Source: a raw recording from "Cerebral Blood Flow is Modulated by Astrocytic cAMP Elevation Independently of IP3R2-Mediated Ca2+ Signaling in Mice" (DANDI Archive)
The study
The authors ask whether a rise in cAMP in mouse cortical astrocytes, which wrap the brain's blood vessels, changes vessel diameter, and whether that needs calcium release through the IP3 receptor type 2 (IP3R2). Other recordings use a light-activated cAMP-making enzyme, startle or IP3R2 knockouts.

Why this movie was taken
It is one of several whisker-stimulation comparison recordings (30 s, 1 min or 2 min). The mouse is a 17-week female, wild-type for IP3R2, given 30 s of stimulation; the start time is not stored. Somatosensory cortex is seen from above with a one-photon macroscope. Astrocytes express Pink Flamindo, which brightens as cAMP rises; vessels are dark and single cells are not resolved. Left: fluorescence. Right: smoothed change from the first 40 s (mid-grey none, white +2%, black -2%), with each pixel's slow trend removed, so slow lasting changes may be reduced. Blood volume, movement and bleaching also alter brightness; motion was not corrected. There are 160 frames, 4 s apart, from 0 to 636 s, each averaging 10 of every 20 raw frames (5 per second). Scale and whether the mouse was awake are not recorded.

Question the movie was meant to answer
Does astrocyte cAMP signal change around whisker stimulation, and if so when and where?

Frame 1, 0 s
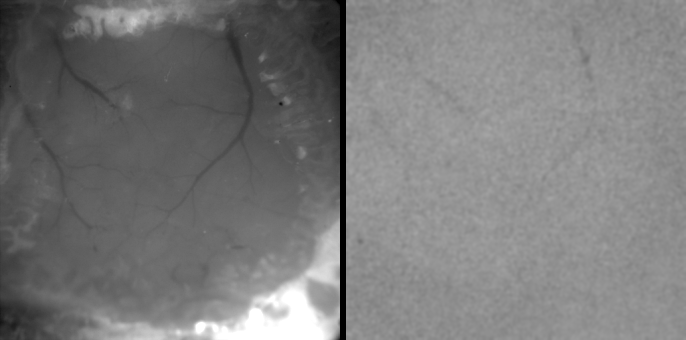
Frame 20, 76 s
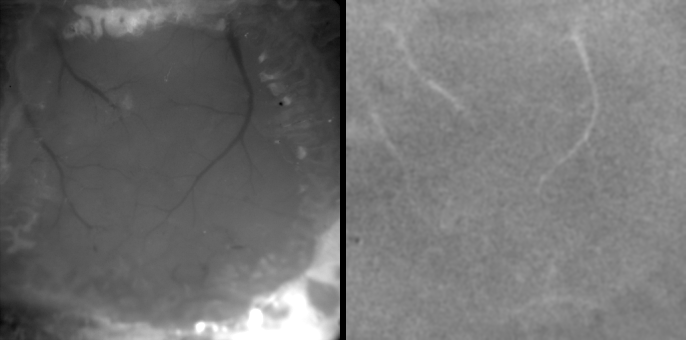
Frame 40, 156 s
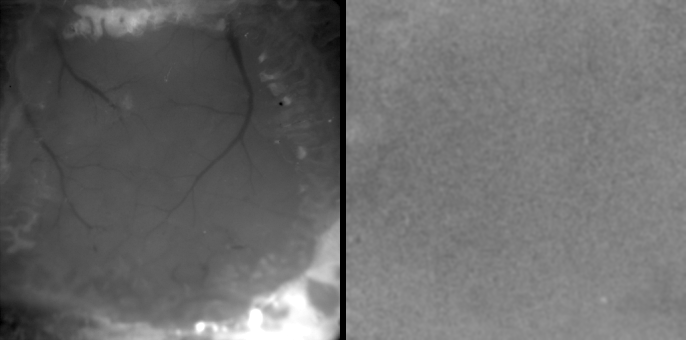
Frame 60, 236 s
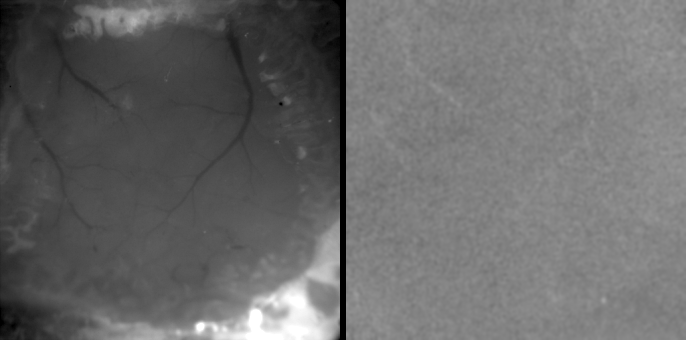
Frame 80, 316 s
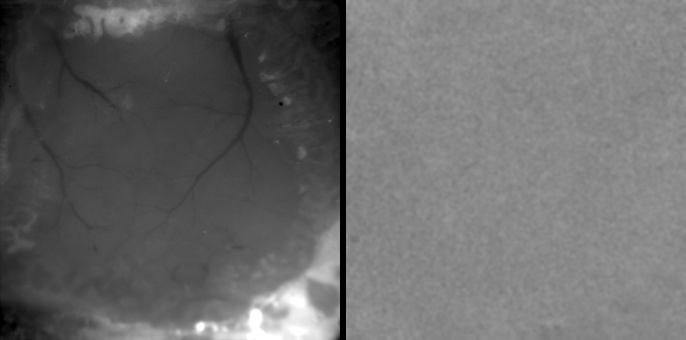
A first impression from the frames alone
Tissue keeps brightening while the trunks fade. At 72-76 s the trunks are strong and the tissue only modestly raised. By 88 s the tissue is at its brightest while the trunks are clearly weaker, and some tissue rise remains at 108 s when the trunks are nearly gone. One blood signal with one time course cannot easily give both. The slow part could be widespread astrocyte cAMP, or a delayed change in small-vessel blood volume. The rise reaches the margins and later drift is nearly as large, so the cAMP reading stays weak.

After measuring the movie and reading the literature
Slow tissue brightening is mostly shared with margin
After whisker stimulation the brain tissue looks brighter for longer than its large vessels do, but most of that rise also appears in the picture outside the cortex, and the part left over starts at once and is small, so it is not good evidence of a delayed cAMP rise in astrocytes.

The tests that would settle this (a cAMP-insensitive reporter, beta-receptor blockade, reflectance) cannot be run here. Those that can give a mixed answer.

The observation is right. Trunk contrast rises to +0.22% at 68 s and is gone by 92 s, while tissue peaks at +0.55% at 88 s and is still +0.3 to +0.4% at 100-116 s. The rise exceeds every later window and survives a fresh bleaching fit of the raw panel. The tail after about 140 s is partly a detrending effect.

Most of the slow rise is not confined to cortex. In 6 of 6 recordings the picture outside the cortical block rises almost as much as inside (0.38 against 0.42% here), and later fluctuations unrelated to the event are shared in the same way. Seven separate outside regions in this movie rise by 0.19-0.43%, against 0.41% in tissue. A whole-field brightness change is the best account of the bulk. Its source is untested, and it tends to follow the stimulus.

It is not the whole account. Subtracting the outer frame leaves nothing beyond null (0.03%), but the frame may carry cortical light. Subtracting the bright margin leaves 0.13% at 80-108 s, beyond null, and 0.16% already at 68-76 s; it is gone by 112-160 s. In the 2 min session of the same mouse that excess is 0.22-0.26% and persists through 112-160 s. So in 2 of 2 recordings from this mouse, some tissue signal starts with the trunks, does not grow, and lasts about as long as the stimulus. At 80-108 s it is beyond null in none of the other 4 recordings with this reference. The two top corners give a delayed excess instead, so the timing depends on the reference. Tissue patches chosen in one session also recur in the other, at 0.03-0.04%.

The method does find local events. In the other mouse, 3 of 3 recordings show a focus that darkens by about 0.2% at 68 s and recovers near 100, 130 and 190 s for 30 s, 1 min and 2 min, as expected of local hyperaemia. The trunks lose about 4-5% of their darkness without a measurable width change, which suggests altered absorption; this is inference.

I read the remainder as sustained local haemodynamics, with cAMP possible but unsupported. The nearest opened work, PMC12119086, shows changes of about 1% in plain GFP through blood absorption; fast and slow vascular phases during 30 s whisker stimulation are known (PMC9780254), and 10 s air puffs rarely raise astrocyte cAMP (PMC6981284). The source paper could not be found.

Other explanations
(a) Widespread astrocyte cAMP as the bulk of the slow rise, about 0.06. For: slow rise after sensory onset, and the sensor brightens with cAMP. Against: most of it lies in the margin too; the excess over bright margin is absent in 4 of 6 recordings; in this mouse it is already full-size at 68-76 s. Not testable here: cAMP-insensitive reporter, beta-blockade.
(b) Local haemodynamics as the bulk, about 0.12; as the cause of the small excess in this mouse, the leading candidate. For: duration matching, and held-out tissue patches in this mouse (0.03-0.04% over surround, until about 112 s with 30 s and 165 s with 2 min) with late maps agreeing at r=0.44 (null maximum 0.18). Against: sign. In the other mouse (3 of 3 recordings: 437, 435, 436) a central focus darkens by about 0.2% from 68 s and recovers near 100, 130 and 190 s for 30 s, 1 min and 2 min.
(c) Detrending as sole cause, about 0.04: shapes the tail, not the 80-108 s rise.
(d) Motion or focus as sole cause, about 0.03: rigid shift excluded; the sharpness index drifts (+1.6% at 80-108 s, +4.9% at 112-140 s here, with similar drifts in 437 and 440), mixed with bleaching and noise, so focus is not excluded.

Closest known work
Nearest: PMC12119086 (opened). GFP in mouse cortex changes by about 1% through haemodynamic occlusion, in two-photon and widefield imaging, including increases at running onset. Same: brightness changes of a fluorophore without its ligand. Different: green GFP, other stimuli, no margin comparison in the passages read.
PMC11177117 (opened): widefield red and green fluorescence with haemoglobin reflectance and a correction for green; same concern, different sensors.
PMC6981284 (opened): astrocyte Pink Flamindo by two-photon; cAMP needs >10 s of noradrenergic axon stimulation (30 s gives about 15%), and 10 s air puffs rarely evoke it. Same indicator; far larger, cell-resolved signal.
PMC9780254 (opened): early and late arteriole dilation during 30 s whisker stimulation in awake mice; same stimulus, diameter and calcium measured.
PMC8270975 (opened): onset times vary between vascular compartments with whisker stimulation.
PMC13624313 (opened): total haemoglobin with brief and prolonged forepaw stimulation, anaesthetised.
PMC5544736 (opened): the indicator, peaks 567/590 nm.
PMC10487464 (opened): macroscope method.
Left as new: nothing firm; only a small duration-matched tissue excess in one mouse.

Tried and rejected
Tests against my reading, all kept. With 6 of 7 single references an excess beyond null remains in some window of the main movie; top-right corner leaves 0.29 at both 80-108 and 112-160 s (null maxima 0.14, 0.16), and top-left leaves 0.10 at 112-160 s (0.08). In 442 bright margin leaves 0.22/0.26/0.21. In 436 the brightest margin leaves 0.15 and 0.10 in the first two windows (null 0.09), and its bottom corners 0.15 (early) and 0.10; 437 and 435 top-right corners leave 0.11 and 0.17 at 80-108 s (0.07, 0.06). Early negative residues occur with the top-left corner (-0.11 to -0.31 in 443, 437, 435, 436), because it rises with the trunks. The darkest blocks rise half as much as the interior in 437 and 435 (0.09, 0.20), so the shared change is not perfectly uniform. My first filing leaned on the outer frame alone; that was too strong.
Not runnable: non-cAMP reporter, beta-blockade, reflectance, stimulator or light log. It is not known which margin pixels are free of cortical light.
Processing: display averages 10 of every 20 frames and detrends each pixel with a fit that includes the event; averaging hides faster timing but cannot create a shared late rise. Detrending can distort the tail. 8-bit panels limit small values.
Rigid motion rejected; clear calibre change of the right trunk not found (noise 1-2%).

